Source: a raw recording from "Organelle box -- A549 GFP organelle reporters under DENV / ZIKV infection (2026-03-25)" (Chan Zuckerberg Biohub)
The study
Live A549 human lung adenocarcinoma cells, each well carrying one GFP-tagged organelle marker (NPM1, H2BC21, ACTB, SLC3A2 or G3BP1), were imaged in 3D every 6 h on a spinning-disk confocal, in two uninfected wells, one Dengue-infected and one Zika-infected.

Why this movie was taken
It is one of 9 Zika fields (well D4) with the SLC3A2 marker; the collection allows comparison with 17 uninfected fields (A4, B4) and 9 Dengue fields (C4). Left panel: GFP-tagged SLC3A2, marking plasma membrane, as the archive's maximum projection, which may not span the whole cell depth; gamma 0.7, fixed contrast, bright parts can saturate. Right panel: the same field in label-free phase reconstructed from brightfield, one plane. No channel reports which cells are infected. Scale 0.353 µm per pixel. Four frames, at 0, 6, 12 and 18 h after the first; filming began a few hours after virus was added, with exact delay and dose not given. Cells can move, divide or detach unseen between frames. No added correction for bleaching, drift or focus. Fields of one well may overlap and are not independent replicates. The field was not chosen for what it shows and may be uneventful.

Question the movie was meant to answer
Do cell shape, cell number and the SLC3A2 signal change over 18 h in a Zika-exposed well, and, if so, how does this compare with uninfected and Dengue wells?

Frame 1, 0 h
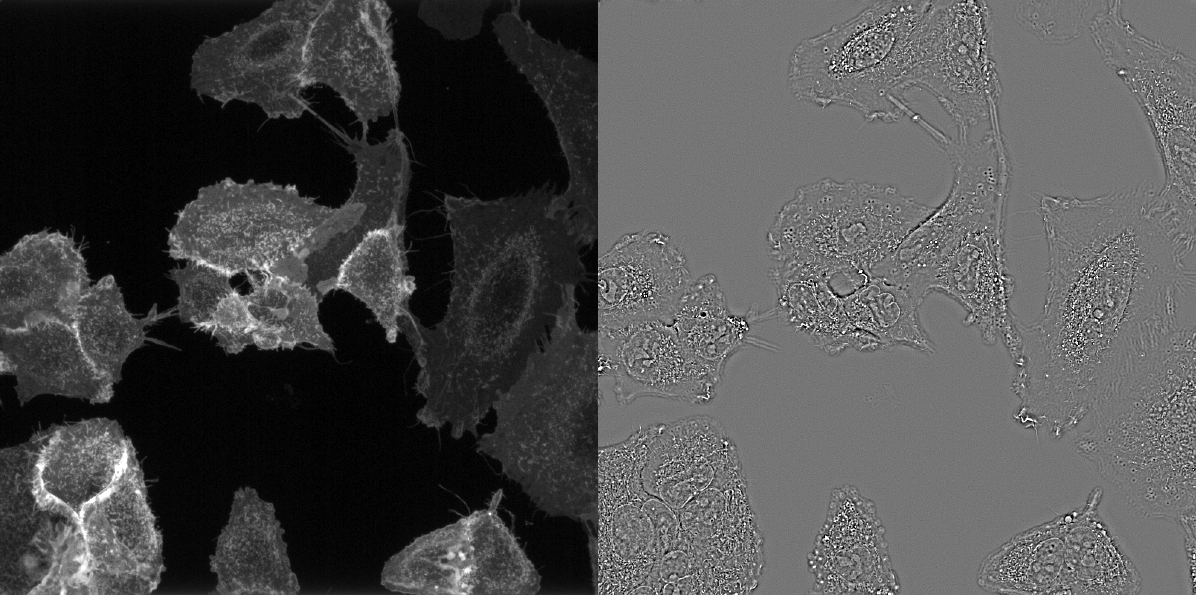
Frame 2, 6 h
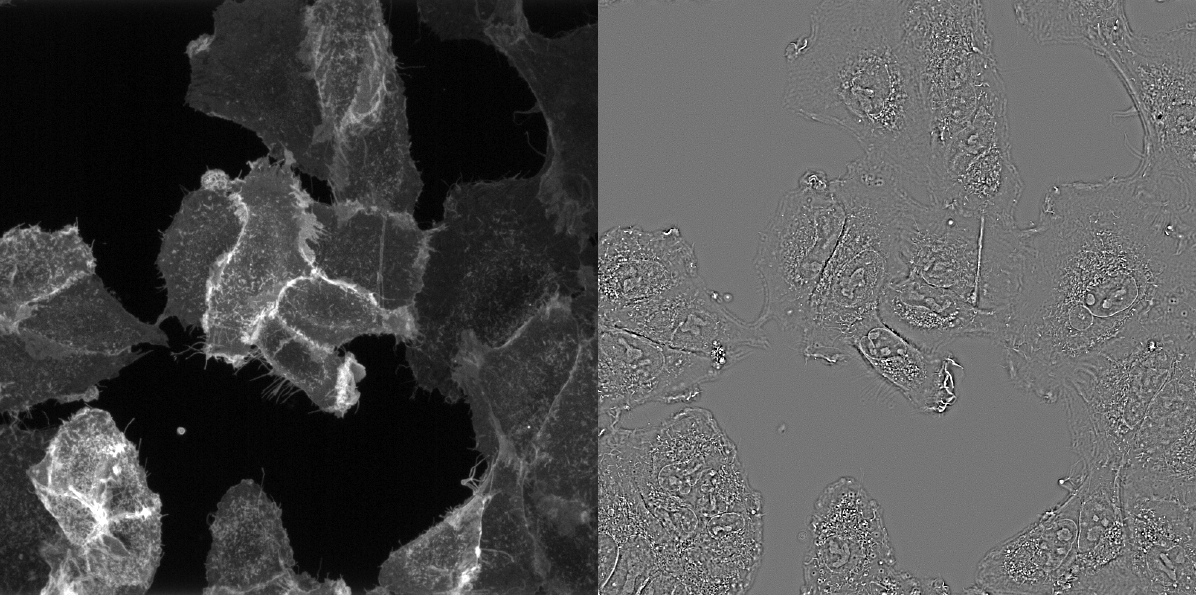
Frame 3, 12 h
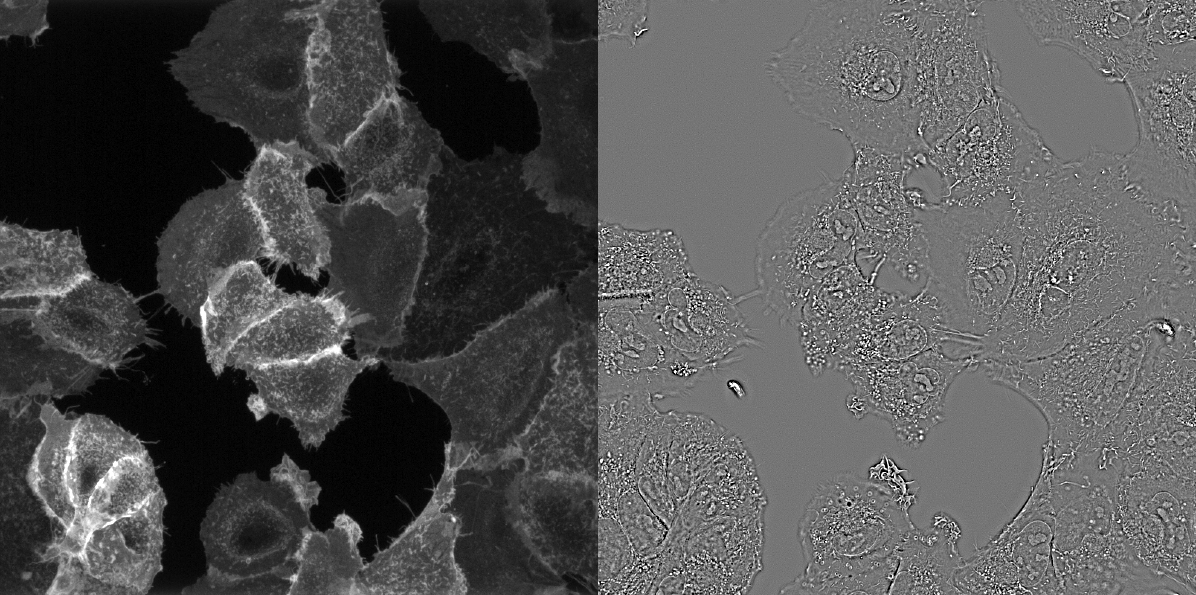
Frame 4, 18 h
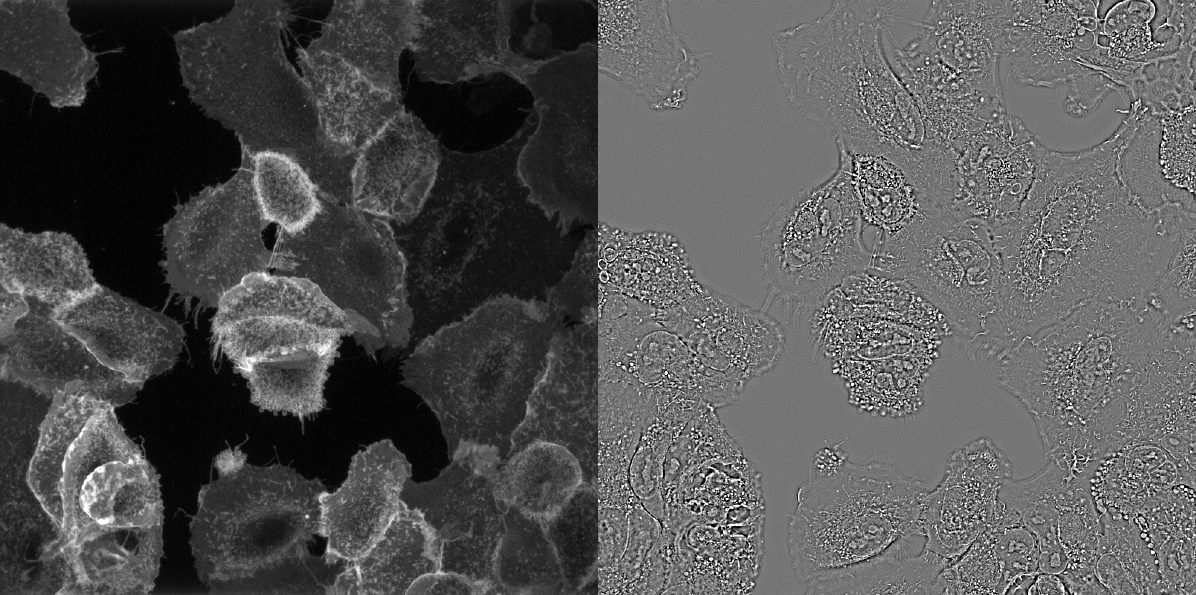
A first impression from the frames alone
Rounded, patchy SLC3A2-rich body inside a cell cluster: possible cell-in-cell event or large membrane-bound vacuole. At 18 h a sharply rounded body with a blotchy bright crescent and a darker, fleck-bearing interior lies within the outline of the cluster. At 12 h oval cell outlines occupied this place, and at 0 h a round cell was already cupped by a thick bright border. Repeated cupping followed by a rounded inclusion is what entosis or engulfment of a dying neighbour could look like. Rounding on top of neighbours, mitosis and a vacuole are alternatives. Maximum projection cannot tell inside from above.

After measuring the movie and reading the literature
Rounded blistered cell, not shown to be swallowed
In one Zika-exposed field, a cell in a crowded cluster appears after six unseen hours as a rounded, patchy body with smooth pockets, which looks more like a blistering or swelling cell than one swallowed by a neighbour, though these flat images cannot show inside from above.

Two things come first. Whether this body lies inside another cell cannot be tested in a maximum projection with one phase plane, and whether the cell is infected or dying cannot be tested without markers. The finding concerns one body, in one cluster, at one of four frames.

The body is real. At 18 h it is about 23 µm across and rounder than the cell traced at the same place at 12 h (eccentricity 0.34 against 0.70), with under 2% of its pixels clipped. Smooth, sharp-edged pockets have appeared in phase inside its outline. Its mean GFP did not rise, and its apparent area gain depends on an imperfect trace.

The suggested history of repeated cupping does not hold. The 0 h cell has a free lamella on open background and an ordinary Y of junctions beneath it, and it cannot be followed through 6 h. The link from 12 to 18 h rests on position alone.

Evidence leans against a cell-in-cell event without excluding it. The rim is strong toward the cluster (0.78) and weak toward the free edge (0.46), and I found no clear second membrane or crescent-shaped host nucleus. Rounded or domed cells with comparable pockets occur in both other Zika fields viewed, so the appearance is not peculiar to this contact; but those cells have not been proven free of engulfment either. I prefer a rounded, blistering or vacuolated cell overlapping its neighbour (about 65%), with entosis or engulfment and simple overlap with clefts at about 15% each.

After review I scored shuffled, unlabelled quadrants at 18 h before reading the key. Pocketed rounded cells appeared in 7 of 12 Zika quadrants, covering all three fields, and in 0 of 8 uninfected and 0 of 4 Dengue. I had seen these fields, quadrants are not independent, and all Zika fields are one well, so well or crowding effects remain possible. One clear case was already present at 12 h in ZIKV_7. A cruder phase index speaks against specificity: Dengue equalled the main Zika field at 18 h, and an uninfected field was higher at 0 h. An automatic detector failed on visible positives.

Projection could produce the appearance of one cell within another, and a focus difference could exaggerate the pockets; neither readily explains the rounder GFP outline.

No paper accompanies the record. The nearest opened papers report entosis in adherent tumour lines, rounding of Zika-infected A549 near 24 h and Zika-associated vacuoles in other cells. What remains is whether the pockets are bounded by plasma membrane. The archive's z-stack would settle enclosure; dextran, an ER marker, a death dye and viral antigen would settle the rest.

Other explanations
Cell-in-cell (entosis or engulfment), about 15%. For: sharp rim, inner granular body, pockets. Against: weak right rim, no clear second membrane, no crescent-shaped host nucleus identified, no entry seen. Test needed: z-stack.
Rounded cell merely above or below neighbours, pockets being extracellular clefts, about 15%. For: crowded cluster, maximum projection; two positive Zika fields are crowded (cell cover 0.99 and 0.88 at 18 h). Against: pockets lie inside the GFP outline, and this field (0.72) is no more covered than the uninfected fields (0.81, 0.86).
Mitosis, about 3%. Mitotic-looking cells in the set show a dark centre, even ring and retraction fibres; this body is patchy and off-centre.
Artefact, about 2%. Clipping is small and there is no sign of a splice; projection or focus may shape details.

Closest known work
Nearest opened for the first reader's idea: PMC5624876, entosis in adherent A431 and MCF7 at 1.5-2%, with an inner round cell in a vacuole and a crescent-shaped peripheral host nucleus. Same: round body, pocket. Differs: A549, and enclosure not shown here.
Nearest opened for my reading: PMC9431523, A549 with Zika at MOI 1 begin rounding about 24 h after infection. Same: line, virus, rounding. Differs: the passages read describe no pockets or blisters.
PMC6971992 (review, opened): cites Monel 2017 for ER-derived vacuoles and paraptosis-like death; Monel was not opened. Differs: pocket origin unknown here.
PMC9555206 (opened): 217 of 247 (88%) Zika-infected neural progenitors vacuole-positive; describes Monel's cells as HeLa, fibroblasts and astrocytes. Differs in cell type.
PMC7349056 (opened): shrinkage and blebbing in Zika-infected RIG-I-knockout A549; wild-type confluency unaffected over 6 days at low dose, which speaks against early death in ordinary A549 unless the dose was high.
Abstract only: PMC13288479, aggresomes in Zika-infected A549; PMC11542918, a giant vacuole from a macropinocytosis-like process.
Left as new: at most, pockets under an SLC3A2 rim in Zika-exposed A549 at 18 h, unverified.

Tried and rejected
Automatic pocket detector: zero everywhere, including visible positives, so uninformative.
Phase-excursion index at 18 h: Zika 0.93, 1.81, 1.13%; uninfected 0.34, 0.24%; Dengue 0.94%, equal to the main field. At 0 h an uninfected field read 1.25% and ZIKV_7 1.51%, higher than two of three Zika fields at 18 h. Not specific; mitotic cells and dark droplets are present in those early frames.
Label-hidden quadrant count: 7 of 12 Zika, 0 of 12 others at 18 h, plus 3 ambiguous, all Zika. Among 24 randomly drawn earlier quadrants, 1 clear (ZIKV_7, 12 h) and 2 ambiguous (ZIKV_7 and main, both 0 h); 11 were Zika and only 1 came from uninfected well A4. I had seen the fields before, so blinding was partial, and quadrants of a field are not independent.
0 h cupping as an earlier stage: rejected, no trackable identity. SLC3A2-Zika search: nothing relevant.

